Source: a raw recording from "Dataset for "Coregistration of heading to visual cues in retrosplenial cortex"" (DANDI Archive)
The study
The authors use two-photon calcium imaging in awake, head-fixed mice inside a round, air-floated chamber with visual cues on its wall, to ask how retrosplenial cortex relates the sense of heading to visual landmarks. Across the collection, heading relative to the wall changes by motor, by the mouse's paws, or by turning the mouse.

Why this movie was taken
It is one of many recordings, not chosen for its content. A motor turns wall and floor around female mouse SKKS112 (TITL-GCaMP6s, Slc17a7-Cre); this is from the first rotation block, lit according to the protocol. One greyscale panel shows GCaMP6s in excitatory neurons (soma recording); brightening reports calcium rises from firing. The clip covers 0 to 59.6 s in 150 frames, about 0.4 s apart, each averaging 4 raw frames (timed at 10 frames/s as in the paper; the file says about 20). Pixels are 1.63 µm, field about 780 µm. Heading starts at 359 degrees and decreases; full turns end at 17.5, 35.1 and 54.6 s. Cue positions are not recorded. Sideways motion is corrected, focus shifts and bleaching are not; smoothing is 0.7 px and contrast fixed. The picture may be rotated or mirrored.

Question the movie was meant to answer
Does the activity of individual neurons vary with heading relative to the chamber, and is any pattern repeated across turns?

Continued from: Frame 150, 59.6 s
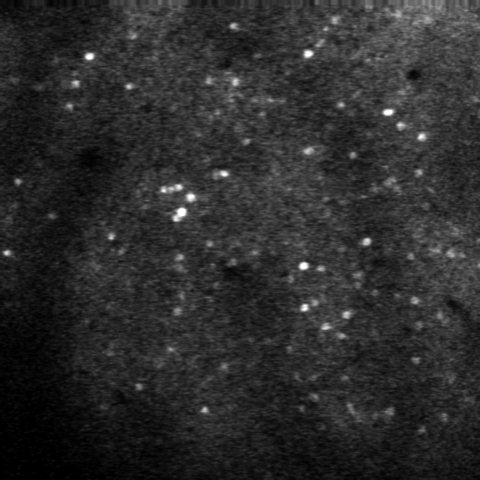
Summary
Excitatory retrosplenial neurons may combine visual landmarks with an internal sense of direction. Here the chamber turned around a fixed head, so any heading signal should come mainly from vision, perhaps helped by the paws. Spikes admit calcium and GCaMP6s brightens, then fades over a second or more.

Throughout 0 to 59.6 s, a scattered minority of neurons was active and its membership kept changing. Some onsets took about 0.4 s, as near 12.8 s, and fit bursts. Many fades took one to three seconds, as firing slowed and calcium cleared. Close neighbours often changed in opposite directions, which argues against arousal alone. Several somata stayed bright for tens of seconds, through high baseline fluorescence or sustained firing.

Activity beside the central vessel shadow was strong around 30.0 s, then waned by 33.2 s. From then on the brain was repeatedly displaced, at about 33.6 to 43.2, 46.0 to 49.2, 53.2 to 53.6 and 54.8 to 59.6 s. Many somata dimmed or brightened together at these steps, and the texture between them changed too. Axial shifts of a few micrometres do this in head-fixed mice without firing [PMC7318612], so much of the later turnover is ambiguous. The turns ending at 35.1 and 54.6 s fall within or beside these episodes.

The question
Partly. Individual neurons clearly vary over each turn, and a few repeat, but the population as a whole does not. Across 355 somata, the average match between turns was no better than when the turns were shifted against each other, and two other recordings measured the same way gave the same result. Turns one and three resembled each other more than either resembled turn two. The best match came about 39 s apart, not the roughly 36 s that separates equal headings two turns apart, so it may be a return of focus or internal state rather than of heading.

One dim soma near the field edge is the best candidate. It brightened near 5, 23.5 and 41 s, about 100 to 130 degrees into each turn, and its repeat was closer than the best cell in 99% of shifted comparisons. A small soma above the central vessel shadow was active late in all three turns. Neither is proof from three turns.

Against tuning, the soma beside the central shadow that came on at 12.8 s stayed bright without a break to about 32 s, more than one turn, so its brightness at 30.0 s is not a repeat. The arc bright at 0.0 s returned in part at 36.0 s, but some of its members were silent at 17.5 s and others were bright at 30.0 s.

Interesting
1. Neighbours about 16 µm apart behave independently. In the pair below the arc, one cell is bright at 0.0 s, the other at 12.8 and 30.0 s, and both at 42.8 s. Preferences may be intermixed without a local map. I am fairly sure of the difference before 33 s, not of tuning. Test: correlate neuropil-corrected traces with distance over many turns.

2. Movement can imitate changing activity. Two of the brightest, steadiest somata of the first 33 s later dim whenever the brain is displaced and recover when it returns, while other cells do the reverse. Focus is the likeliest cause, though movement-linked firing could add to it, and neuropil texture itself carries some calcium signal. Test: add a calcium-independent marker and track depth.

3. Fine branches link the bright cluster at 30.0 s. They are probably dendrites or axons filled with calcium during strong firing. Confidence is moderate, since focus could expose them. Test: image somata and branches together at higher resolution, with a structural marker.

